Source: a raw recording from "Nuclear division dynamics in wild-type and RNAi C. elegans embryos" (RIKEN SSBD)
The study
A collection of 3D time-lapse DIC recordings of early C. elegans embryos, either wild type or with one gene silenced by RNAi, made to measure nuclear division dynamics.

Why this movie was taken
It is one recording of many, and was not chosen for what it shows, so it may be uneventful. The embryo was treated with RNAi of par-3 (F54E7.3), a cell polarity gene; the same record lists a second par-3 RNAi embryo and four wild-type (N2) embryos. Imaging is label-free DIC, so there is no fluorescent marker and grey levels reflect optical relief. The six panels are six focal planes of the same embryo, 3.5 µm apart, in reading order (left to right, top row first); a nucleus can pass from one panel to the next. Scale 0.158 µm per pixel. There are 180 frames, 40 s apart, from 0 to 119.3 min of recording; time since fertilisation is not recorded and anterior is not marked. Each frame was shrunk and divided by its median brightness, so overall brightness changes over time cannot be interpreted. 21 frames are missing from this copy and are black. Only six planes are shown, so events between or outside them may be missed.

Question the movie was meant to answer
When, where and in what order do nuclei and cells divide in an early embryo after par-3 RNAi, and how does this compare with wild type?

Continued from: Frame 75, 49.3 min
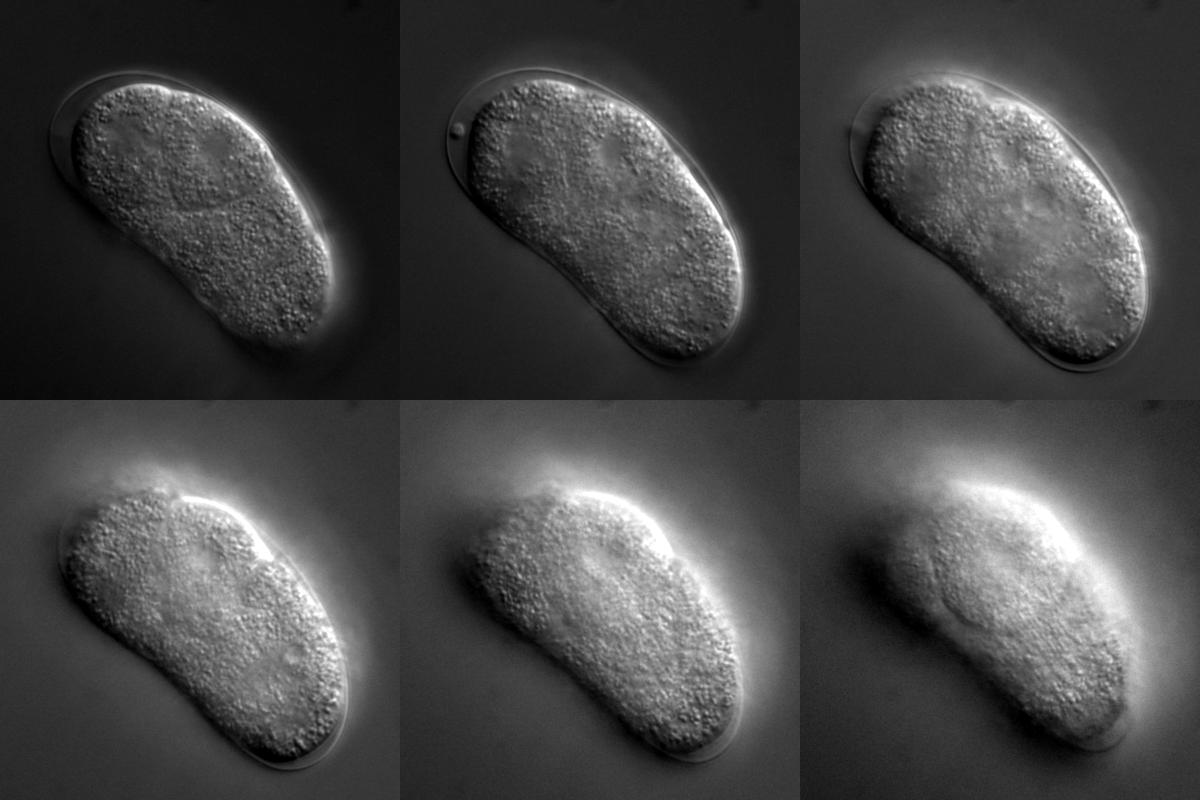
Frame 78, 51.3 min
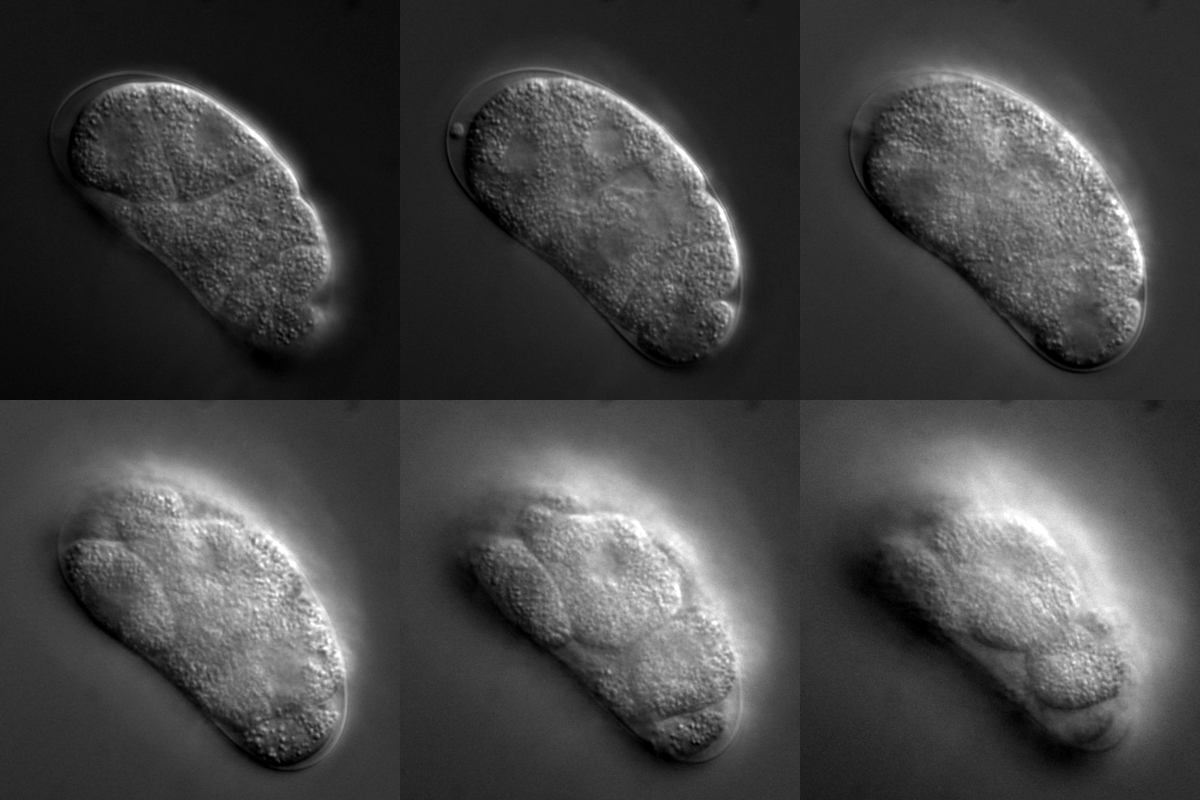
The embryo has moved from mitosis into cytokinesis on both the AB and P1 sides, heading from four cells toward eight. A notch at mid-length on the convex flank deepens at 50.0 min, probably at the AB-P1 contact. By 50.7 min clefts have appeared at both ends: one splits the anterior tip in the deeper planes, and another cuts the convex flank near the posterior tip, then deepens by 51.3 min. Their appearance in the same frame extends the near-synchrony into cytokinesis, fitting loss of PAR-3-dependent timing.

Some notches could instead be old contacts deepened by mitotic rounding, since rising actomyosin tension makes cells bulge apart. Sharp-edged clear zones beside the boundaries are probably separated spindle poles with re-forming nuclei. The posterior tip cell looks small, but its volume is uncertain in these planes, so unequal division is not shown. Spindle axes also remain uncertain, and complete separation of all four pairs cannot be confirmed yet.

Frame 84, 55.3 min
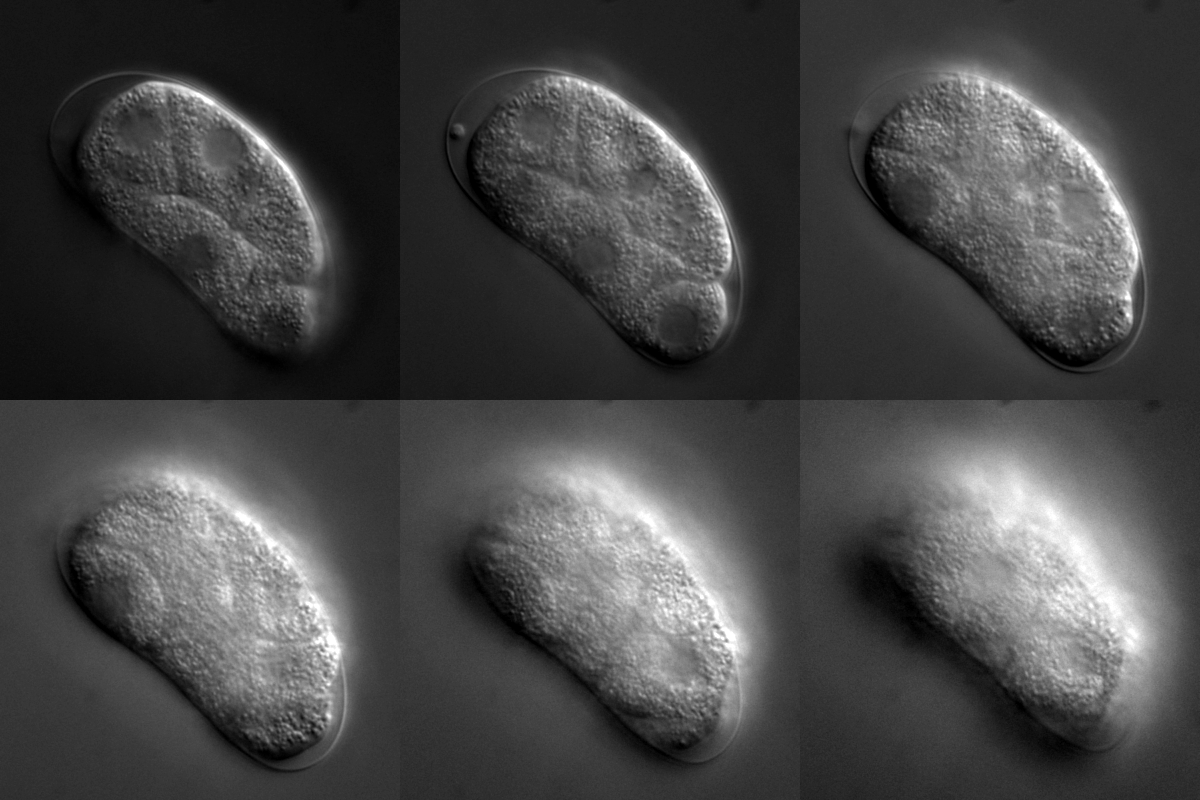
The embryo has left mitosis and reached about eight cells, as its cells rebuild nuclei and tighten their contacts. By 52.0 min the posterior tip cell has a clear nucleus, and by 52.7-53.3 min anterior cells and the concave-flank cell show rounded ones. At 55.3 min I can trace eight nuclei through the planes: paired anterior nuclei in shallow cells, others in flank and tip cells, and two fainter ones in deep cells. All are in interphase together, with no cell obviously still dividing, so the absence of a long P-lineage delay continues to fit PAR-3 loss.

The deep cells, separately rounded at 51.3 min, soften their contacts gradually: the central ones by about 53.3 min, the deep posterior and anterior concave-flank cells only by 54.7-55.3 min. Mitotic tension is probably falling while cadherin contacts spread. The shallow cells also rearrange: the convex-flank cell extends backward while the concave-flank cell elongates beside it, turning their shared boundary oblique. Packing within the shell probably drives this. The tip cell stays bulged behind a notch; unequal division remains unproven.

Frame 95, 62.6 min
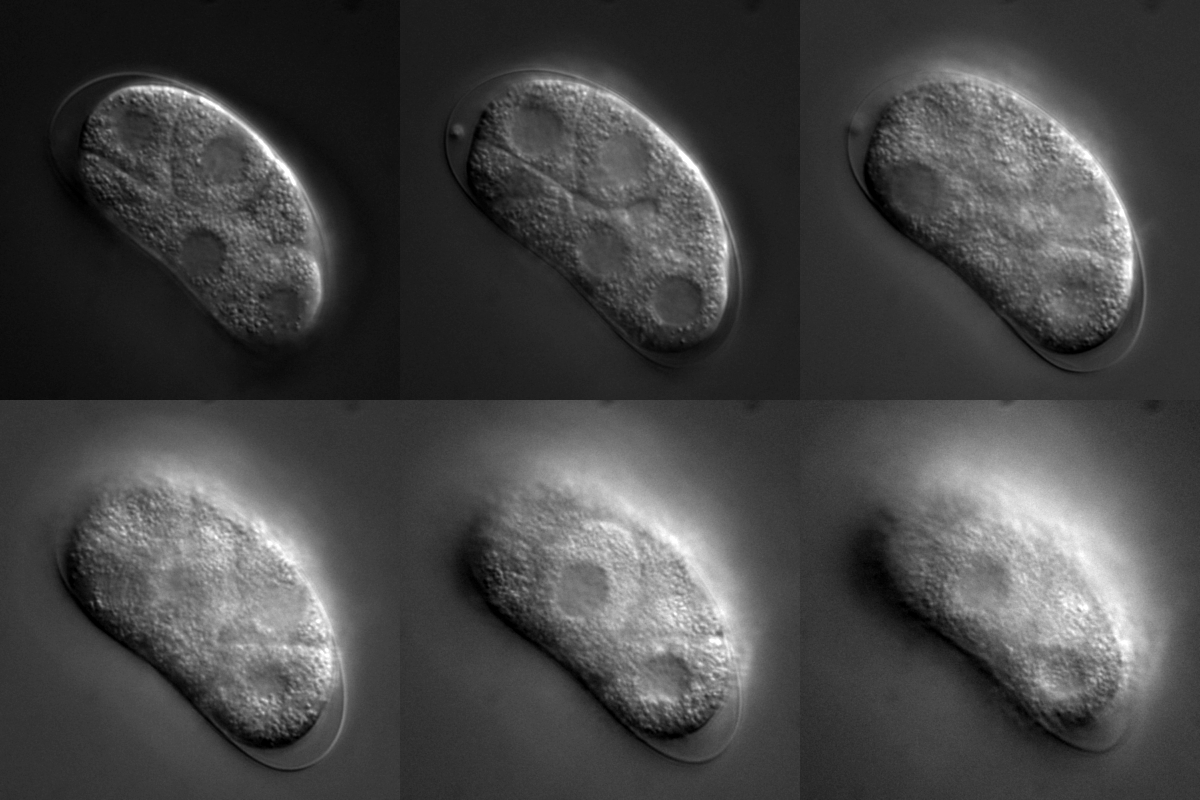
The embryo has spent this interval in eight-cell interphase, with its nuclei swelling and its cells still settling against one another. I can again trace about eight nuclei through the planes. The second anterior nucleus now fills more of its cell, and the deep central one, faint at 55.3 min, has a distinct outline by 61.3-62.6 min, although drift between planes could add to both changes. The growth probably reflects nuclear import, usually alongside DNA replication. Most outlines are intact; the convex-flank nucleus has blurred since 60.0 min, which may be drift rather than envelope breakdown. With no clear mitotic entry, the order of the next divisions remains open.

The notch beside the posterior tip cell has gone by 58.0 min, probably because cortical tension fell and its contacts widened. Its earlier small appearance may therefore have owed something to rounding, further weakening the case for unequal division. By 61.3 min the anterior concave-flank cell also reaches a shallower plane, meeting the anterior pair along a straighter, oblique boundary, so packing is still changing without division.

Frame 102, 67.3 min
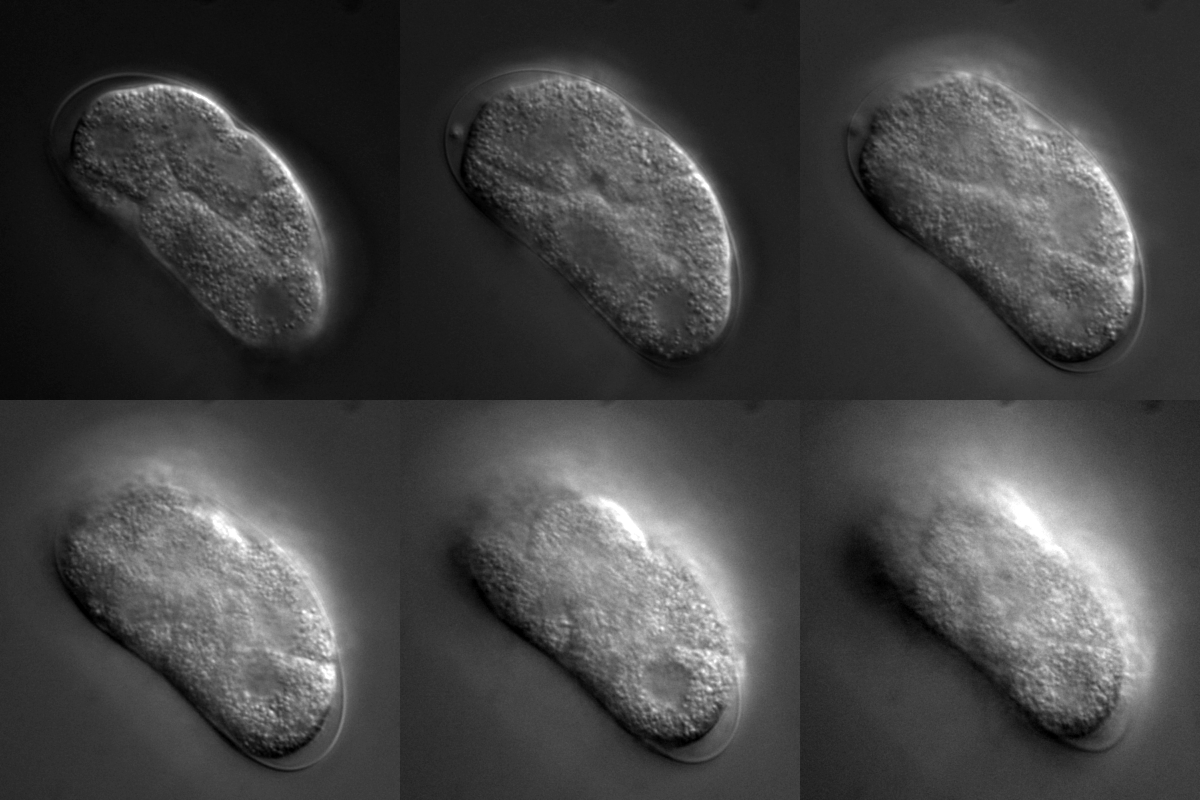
The eight-cell embryo has entered its next mitotic round from the anterior and deep central side, and the posterior cells are now trailing. The deep central nucleus was crisp at 63.3 min, softens at 64.0 min and is gone by 65.3 min. The anterior pair and the anterior concave-flank cell lose their outlines over about 64-66.6 min, leaving diffuse or elongated clear zones, probably spindles forming after CDK1-driven envelope breakdown. The mid-embryo nucleus persists until 66.6 min and is blurring at 67.3 min, while the deep posterior-tip nucleus is still round. If these groups are AB and P1 descendants, as their positions suggest, the lag is now at least two minutes, so synchrony is only partial. Small timing differences may be accumulating, or some polarity may remain.

The dividing cells are rounding up: notches open on both anterior flanks by 67.3 min, and the deep cell bulges toward the convex flank, as expected from mitotic cortical tension. No completed furrow is clear yet.

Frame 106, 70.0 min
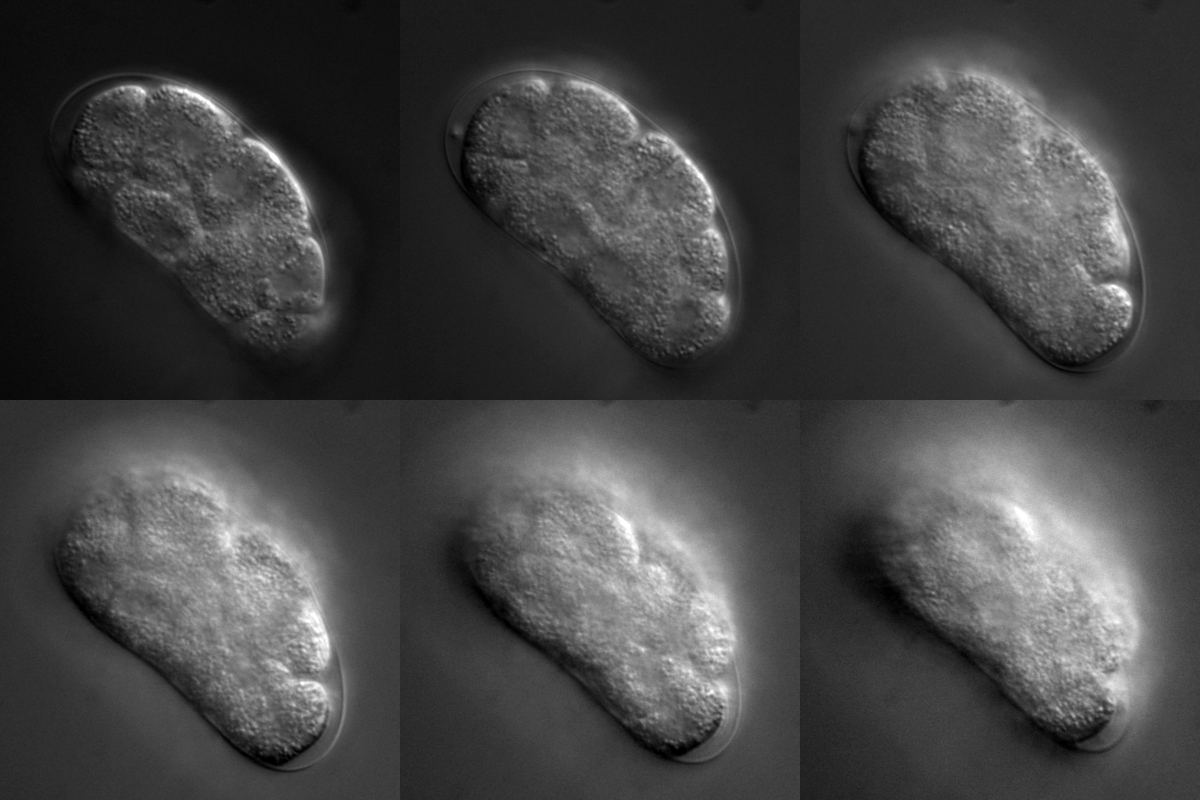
The embryo has moved from mitosis into cytokinesis at both ends, and the posterior cells have largely caught up. At 68.0 min a notch opens at the anterior tip in the shallow planes, and the deep central cell bulges sharply from the convex flank. A round clearing still sits in the shallow posterior cell. By 70.0 min that clearing is gone; a new boundary isolates a small posterior tip profile from a neighbour holding a clear zone. The long concave-flank cell is also crossed by a fresh boundary, leaving a rounded cell at its anterior end. These are probably new divisions driven by actomyosin furrows.

The deepest posterior cleft follows a contact already present at 67.3 min, so mitotic rounding, not cleavage, probably deepened it. The posterior lag seems to be only about two minutes, although the unrecorded interval hides exact furrow onset. Timing therefore remains much closer than in wild type, favouring accumulated drift over strong residual polarity. The cell number is rising beyond eight, but sixteen cells cannot be confirmed.

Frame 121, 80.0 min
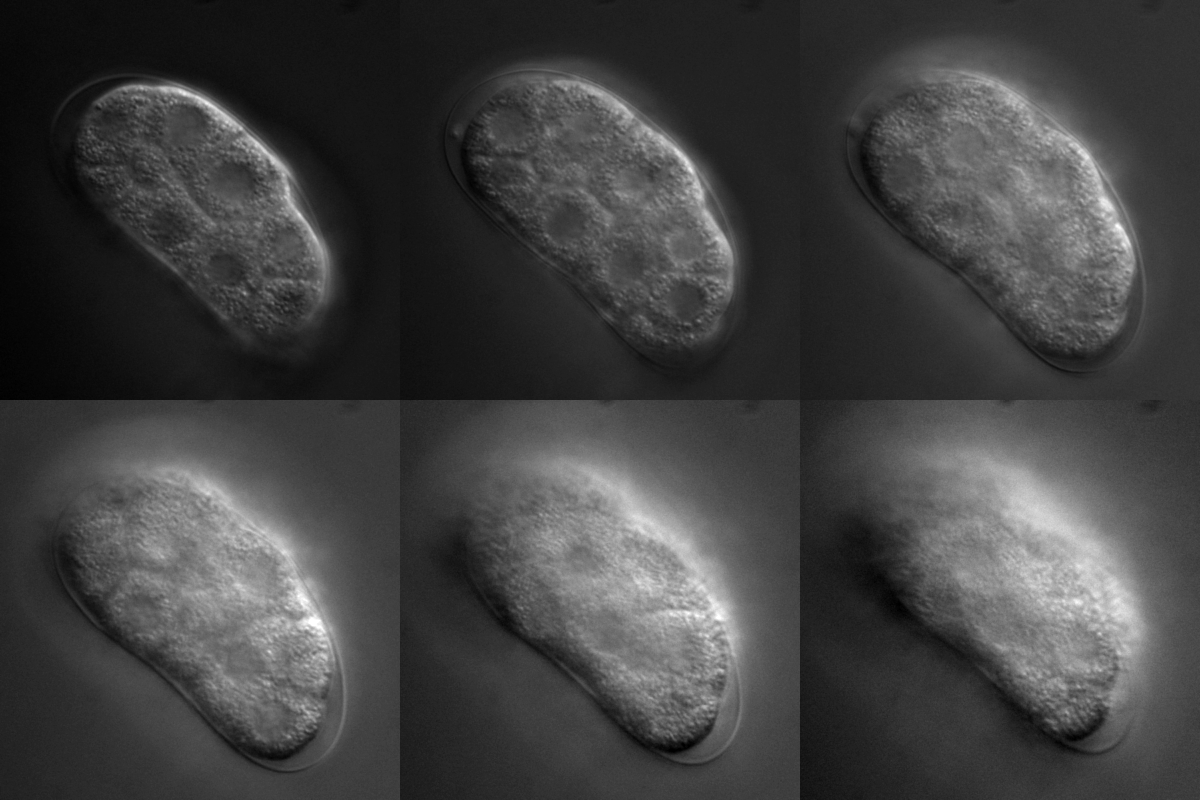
The embryo has left mitosis and is in a shared interphase, rebuilding nuclei and resealing its contacts after the third round of division since the two-cell stage. By 72.0 min granule-free nuclei are forming on the anterior, concave-flank and posterior-tip sides alike. By 73.3-74.6 min they are round, and by 80.0 min larger and sharper, probably through nuclear import alongside DNA replication. The posterior cells therefore recovered alongside the anterior ones, supporting only a small lag. At least ten nuclei are traceable through the planes, so the count exceeds eight, but blur in the deep planes prevents confirming sixteen.

The deep posterior-tip cleft has largely closed by 72.0 min, and the remaining convex-flank notch flattens into a straight contact by 78.6 min. Falling cortical tension and spreading cadherin adhesion probably drive this. The posterior-tip cell now holds a nucleus similar in size to its neighbours', so its small profile at 70.0 min was probably partly a matter of slicing, and unequal division remains unproven. No new mitotic entry is clear.

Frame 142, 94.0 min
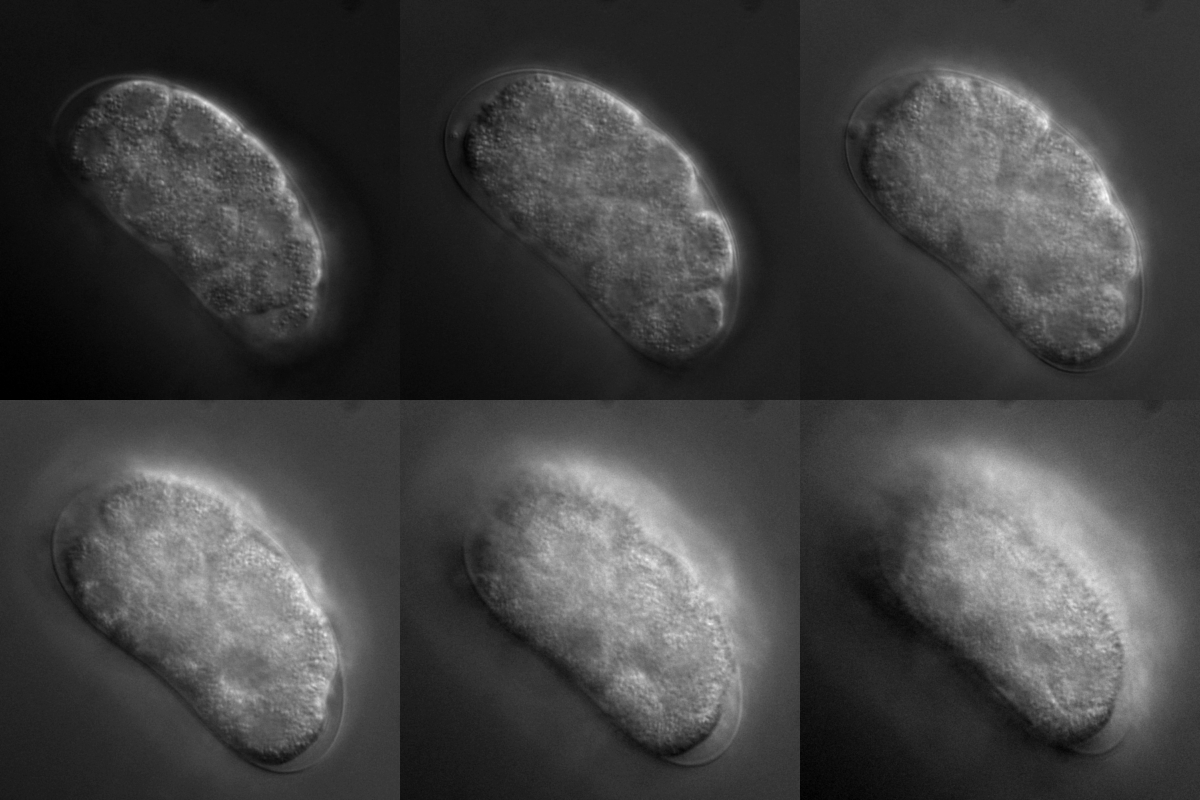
The embryo has gone through most of another mitotic round, adding smaller cells, and its cycles are slowing. Nuclei are large and crisp at 84.6 min. The anterior shallow ones are softening by 86.6 min, while the mid-embryo and posterior shallow ones stay intact; by 89.3 min most shallow outlines have dissolved, as expected from CDK1-driven envelope breakdown. This is about 22 min after the last entry, against roughly 17-18 min before, probably because smaller cells have a higher DNA-to-cytoplasm ratio.

Mitotic tension rounds the posterior shallow cell behind a deep convex-flank notch at 89.3 min. By 91.3-92.0 min new clefts, probably cleavage furrows, separate smaller cells there, and by 94.0 min several bulge along that flank. Round nuclei in an anterior shallow cell and near the posterior tip suggest mitotic exit.

The deeper cells trail. A mid-depth anterior nucleus is still round at about 92 min, and a deep posterior one near the convex flank fades only between 92 and 94 min. Two others, one deep in the posterior and one at mid-depth at the tip, keep rounded nuclei at 94.0 min, when the shallow cells are already dividing. They are now at least 5 min behind, so synchrony is breaking down in particular cells. Blur at depth prevents a reliable count.

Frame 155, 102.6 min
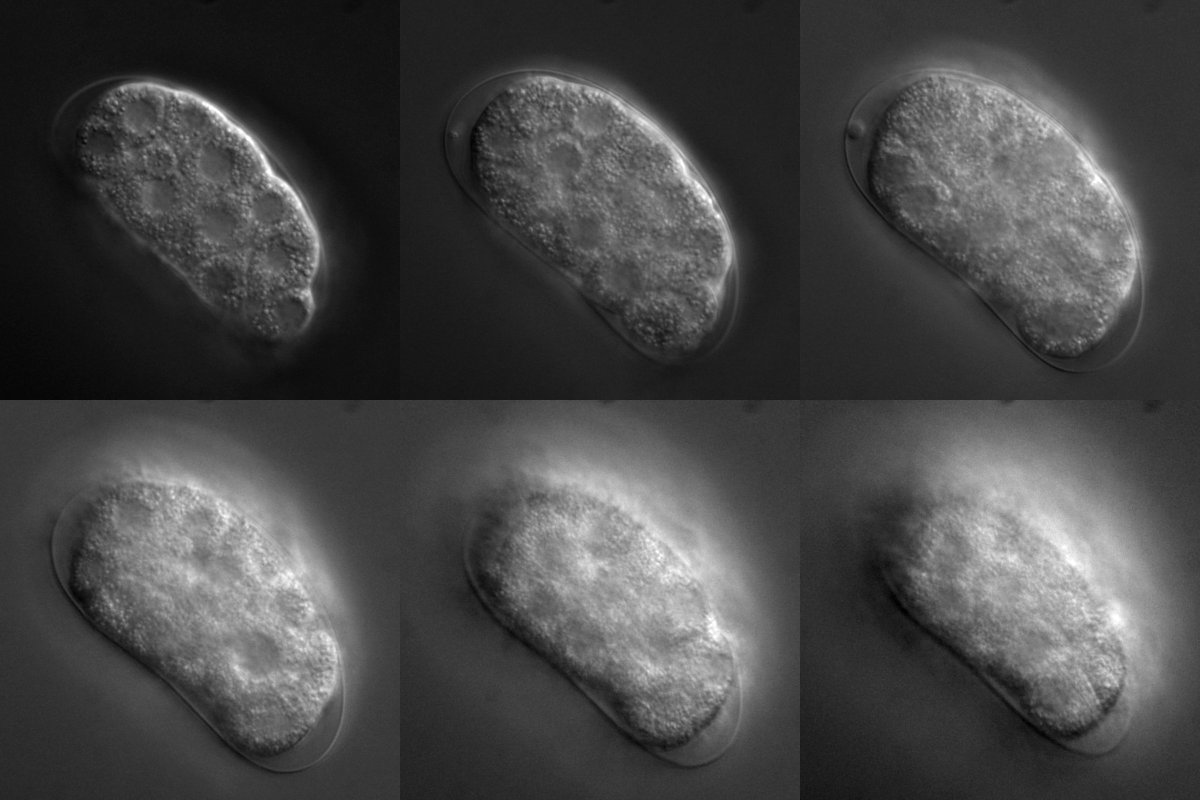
Most of the embryo has completed this mitotic round and returned to interphase, but two posterior cells have stayed out of it. The shallow cells recover first: a few blurred clear zones at 95.3-96.6 min become several round nuclei by 98.6-100.0 min. By 102.6 min about a dozen are traceable through the planes from anterior to posterior, probably enlarging by nuclear import.

The deep posterior cells differ among themselves. The one near the convex flank divides late: a new boundary crosses its region in the deepest planes at 96.6 min, about 4-5 min after the shallow clefts. The deep central posterior cell and the mid-depth tip cell instead keep rounded nuclei through most or all of the interval, and the tip nucleus is traceable without a break since about 75 min. They are therefore not recovering from this round but have not yet entered it, more than 12 min behind the shallow cells. In wild type the gut precursors Ea and Ep likewise take 40-42 min against 22-24 min for their MS cousins [PMC4152275], so some lineage-like timing may survive here; that identity is a guess.

The mid-flank notch peaks around 95.3-96.6 min and then becomes shallower, as after earlier cytokineses. A small, smooth, rounded posterior cell with its own nucleus protrudes in the shallowest plane from 101.3 min; its small profile does not establish unequal division.

